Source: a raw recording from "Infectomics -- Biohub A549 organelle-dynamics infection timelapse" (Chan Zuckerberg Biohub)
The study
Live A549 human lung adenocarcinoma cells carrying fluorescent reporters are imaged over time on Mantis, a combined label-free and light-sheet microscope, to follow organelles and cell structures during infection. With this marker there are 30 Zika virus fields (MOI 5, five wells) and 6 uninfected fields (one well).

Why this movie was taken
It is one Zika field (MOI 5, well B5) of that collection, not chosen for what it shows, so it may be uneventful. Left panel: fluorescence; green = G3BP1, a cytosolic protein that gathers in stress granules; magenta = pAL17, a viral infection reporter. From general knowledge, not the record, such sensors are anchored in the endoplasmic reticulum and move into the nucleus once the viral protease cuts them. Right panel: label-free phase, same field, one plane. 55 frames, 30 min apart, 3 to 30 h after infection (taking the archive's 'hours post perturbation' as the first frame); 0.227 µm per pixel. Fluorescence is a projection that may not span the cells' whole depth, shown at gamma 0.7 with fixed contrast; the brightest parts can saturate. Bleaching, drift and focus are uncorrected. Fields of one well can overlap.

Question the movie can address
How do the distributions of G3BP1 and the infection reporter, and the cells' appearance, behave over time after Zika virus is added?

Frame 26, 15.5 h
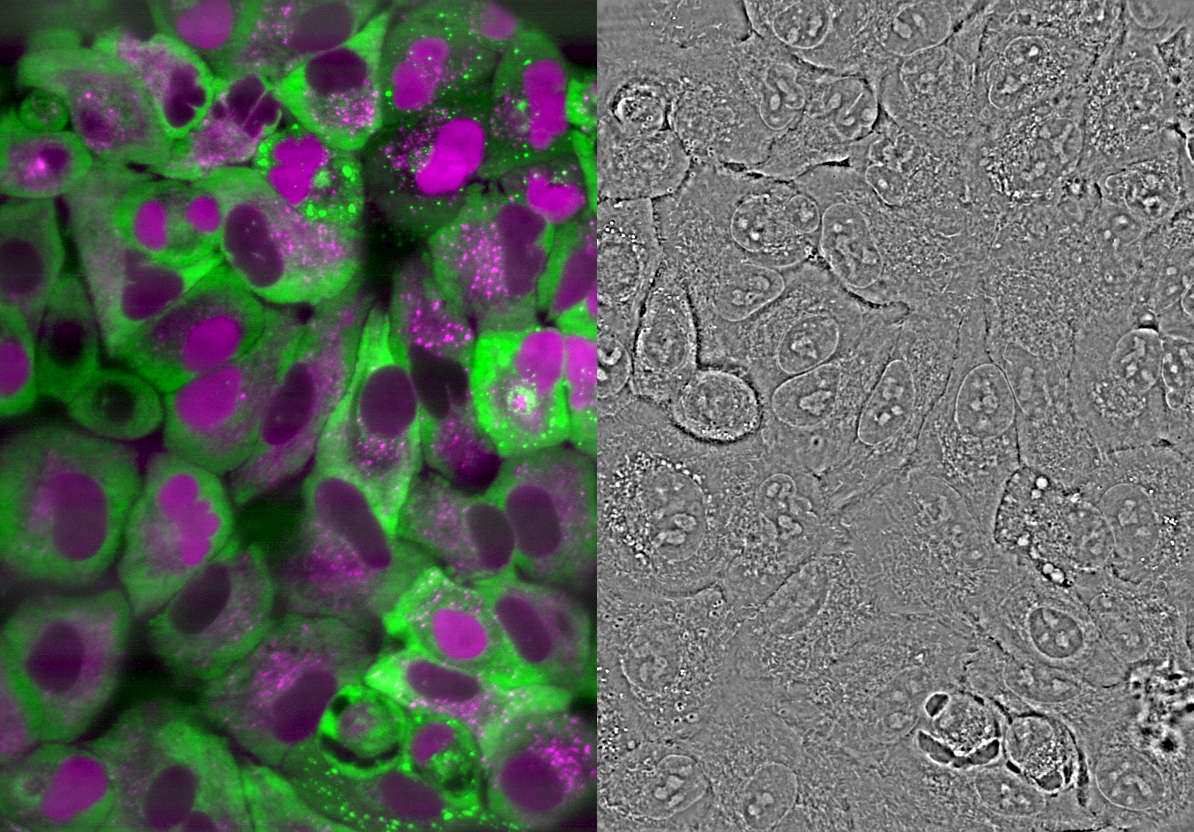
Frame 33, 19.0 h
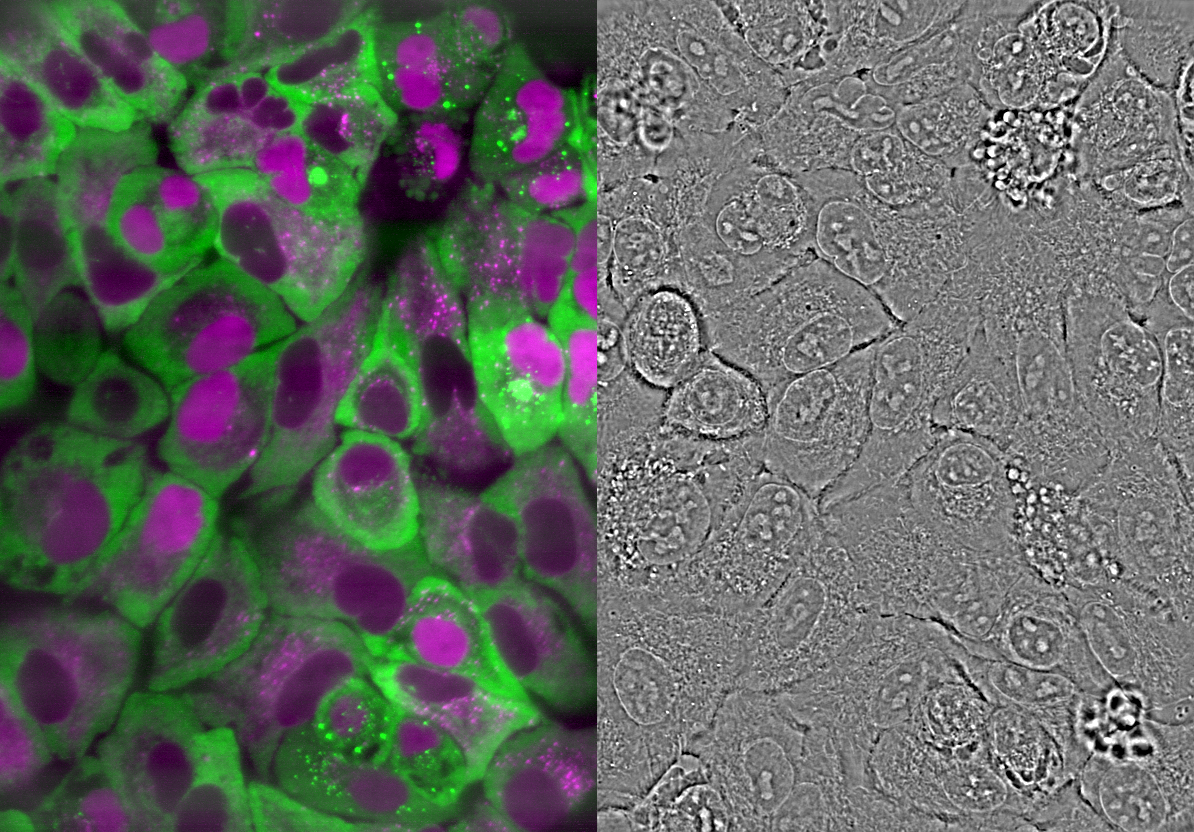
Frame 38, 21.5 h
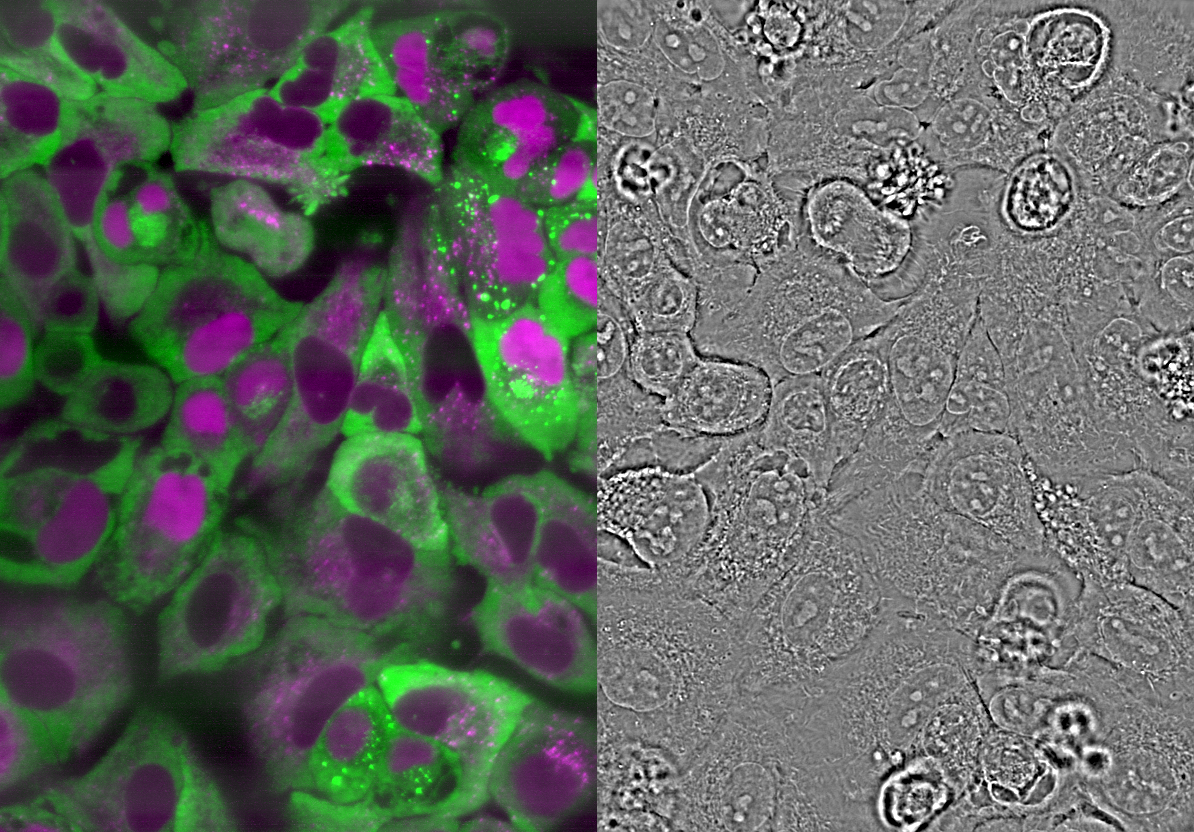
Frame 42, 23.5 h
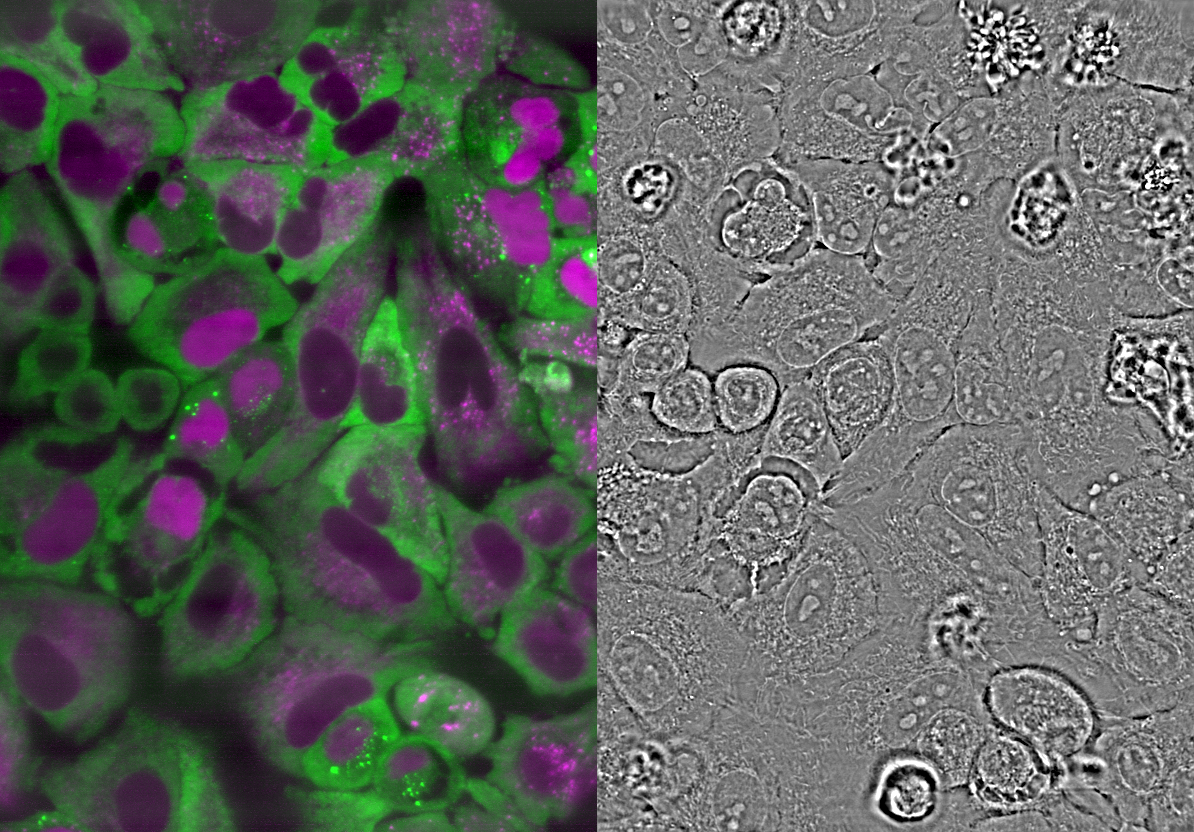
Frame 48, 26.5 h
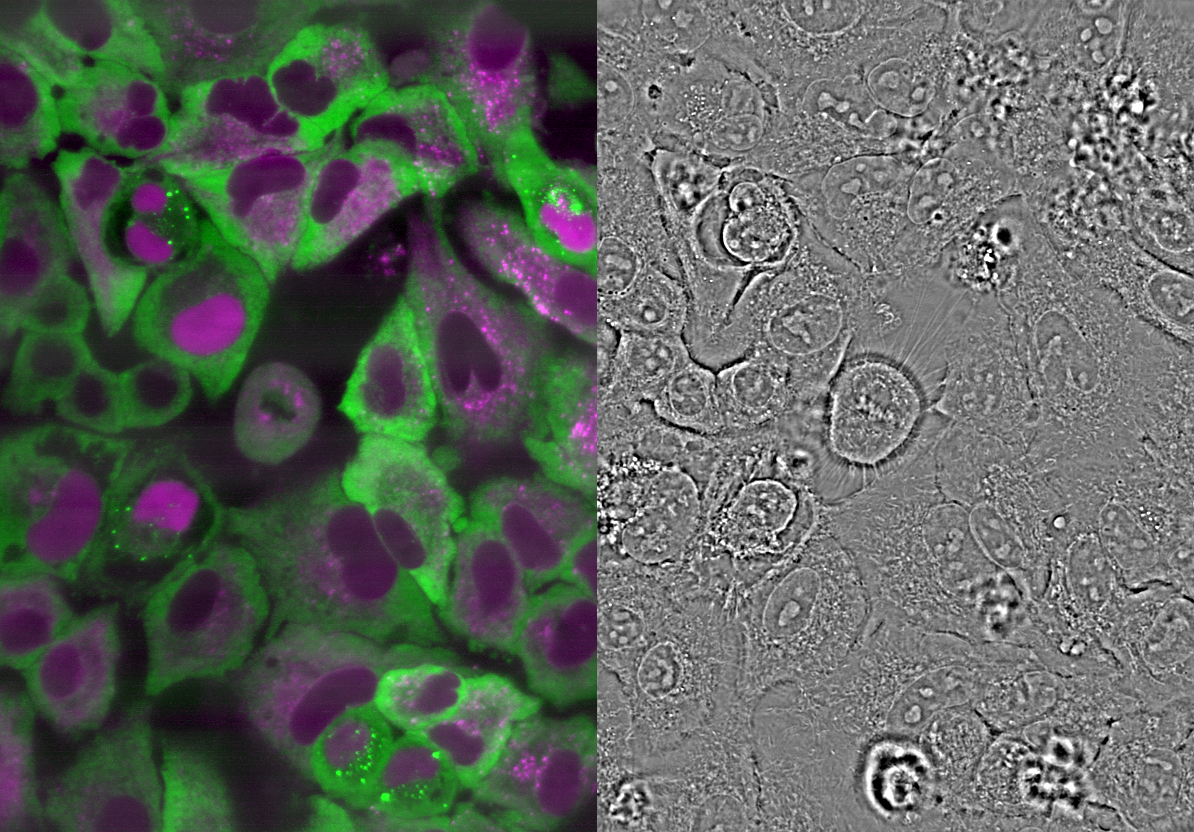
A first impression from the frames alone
A cell with apparent viral protease activity completes mitosis, and both daughters collapse almost together. The frames show a rounded mother at 20.0 h, two daughters by 20.5 h, nuclear reporter regained by 21.0 h and both cells failing around 24.5-25.0 h. Similar death times in sisters suggest that the time to death is largely set by inherited state, such as viral load or death-pathway proteins. Sister concordance is known in drug-induced apoptosis; whether it holds for Zika-induced death is an open question here. One pair cannot exclude chance or a local killing event.

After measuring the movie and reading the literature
Infected sisters died together; most pairs did not
A Zika-exposed cell with a positive infection reporter divided and both daughters collapsed within about half an hour of each other, but the other three sister pairs whose deaths could both be timed died about 2, 4 and 9.5 hours apart, so this one match is no evidence for a shared death clock.

First, what is missing: nothing here identifies virus or death pathway directly, and the full 30-field pair census that the claim needs was not possible. The partial census that was possible went against the claim.

The event itself is real, once. Left of centre, a cell fills its nucleus with the infection reporter, has a bout of G3BP1 granules (16.0-17.5 h), clears them, and divides, with a metaphase plate at 20.0 h and two daughters at 20.5 h. Both daughters regain nuclear reporter by 21.0 h, the right one about 25-35% dimmer, and granules peak in both at 22.0 h. Both are intact at 24.0 h, collapsing at 24.5 h and blebbed debris at 25.0 h. Neighbouring nuclei stay steady, so neither focus nor exposure explains it. The projection could hide depth or make stacked cells look adjacent, and 30-min sampling hides the order of the collapses; but the single-plane phase channel shows the same plate, daughters and debris, so projection did not create the event. Values are gamma-reversed display levels and can saturate.

The interpretation is not supported. I followed eight sister pairs in five Zika fields from five wells. Both deaths could be timed in four, and only this pair, 1 of 4, died within half an hour. The others died about 2 h (C6), 4 h (B6) and 9.5 h (D5) apart. The D5 sisters both had nuclear reporter and granules and lay side by side, so in that pair neither shared origin nor contact forced joint death. In two more pairs one sister died and the other was alive in the last frame; in two, neither died. Random pairs of deaths from the same fields were on average no further apart, 3.1 h against 3.9 h, and at least one near-simultaneous pair in four has a chance of about 0.58.

Evidence on the other side: the shared granule peak, 2 of 4 timed pairs within 2 h, both sisters surviving in two pairs, and a weakly positive pair that vacuolated nearly together. Deaths were scored by eye, the lists are incomplete, and one 9.5 h gap dominates the mean. A moderate sister correlation remains possible, and Zika as cause is inferred: in one uninfected field no sister pair was seen to collapse together, but sisters were not tracked there.

No paper accompanies the record. Correlated sister death times are published for drug-treated leukemia cells (PMC6303304), and death of progeny after division for Zika-infected neural progenitors (PMC5180086). What remains new is one coincident example, and a caution against reading it as a rule.

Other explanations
(1) Inherited state largely sets death time: 17%. For: this pair also shared a granule peak at 22.0 h; 2 of 4 timed pairs died within 2 h; a further pair at the bottom of the main field, weak in reporter and not among the 8, vacuolated 1-1.5 h apart and both lived to 30 h; both sisters survived in 2 of 8 pairs. Against: gaps of 4 and 9.5 h in 2 of 4; no excess over random pairs. A moderate correlation is not excluded. (2) One collapse triggered the touching sister, or a local event hit both: 16%. For: same frame, in contact, and 30 min is too coarse to order them. Against: in 1 other pair the sisters were adjacent and died 9.5 h apart; touching neighbours here survived. (3) Mitotic damage: 5%. For: progeny death is reported in Zika-infected neural progenitors. Against: a plate and two separate nuclei formed. (4) Imaging artefact or misidentified daughters: under 2%.

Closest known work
Nearest, opened: PMC6303304 (passages): leukemia cells on vincristine; sister times to death are correlated, and it cites earlier reports that sisters tend to undergo apoptosis quite synchronously. Same question; a drug rather than a virus. What is left as new: only the example in Zika-infected A549 cells, and it does not show a correlation. PMC5180086 (passages): Zika-infected human neural progenitors imaged live; abnormal mitoses and death of progeny, including bipolar division followed by death in interphase; no sister-timing comparison in the passages read. PMC6039982 (passages): A549 cells on yessotoxin; sisters tend to share death modality. PMC9640912 (passages): a flavivirus protease reporter enters the nucleus from about 8 h of dengue infection; not necessarily pAL17. PMC13288479 (passages): Zika and West Nile in A549; one-sided replication vesicle clusters and an aggresome response that delays death pathways; granules shown for West Nile. PMC6613768 (listing only): Zika disrupts arsenite-induced stress granules. Searches on sister death timing in virus infection returned no direct test; the search covers only titles and abstracts of open papers.

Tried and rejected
An automatic death finder based on phase roughness flagged normal texture and focus changes and was dropped; deaths were scored by eye. A fall of the right daughter's nuclear red to 0.89 of its surroundings looked like sister divergence, but a position-tolerant measure held at 0.33-0.42: the fixed window had slipped off the nucleus. Two B6 mothers that rounded at f26-31 were left out because their daughters' death times are ambiguous or censored; one of those daughters burst at f50 while its sister stayed as a vacuolated cell, which would have spoken against synchrony. The main-movie division at f27-28 has reporter-negative daughters. A C5 pair born at f2 and further crops could not be displayed, so that pair is not counted. The random-pair comparison uses approximate, non-exhaustive death lists that include the sisters' own deaths, and its mean is dominated by the single 9.5 h gap (median sister gap 3.0 h).

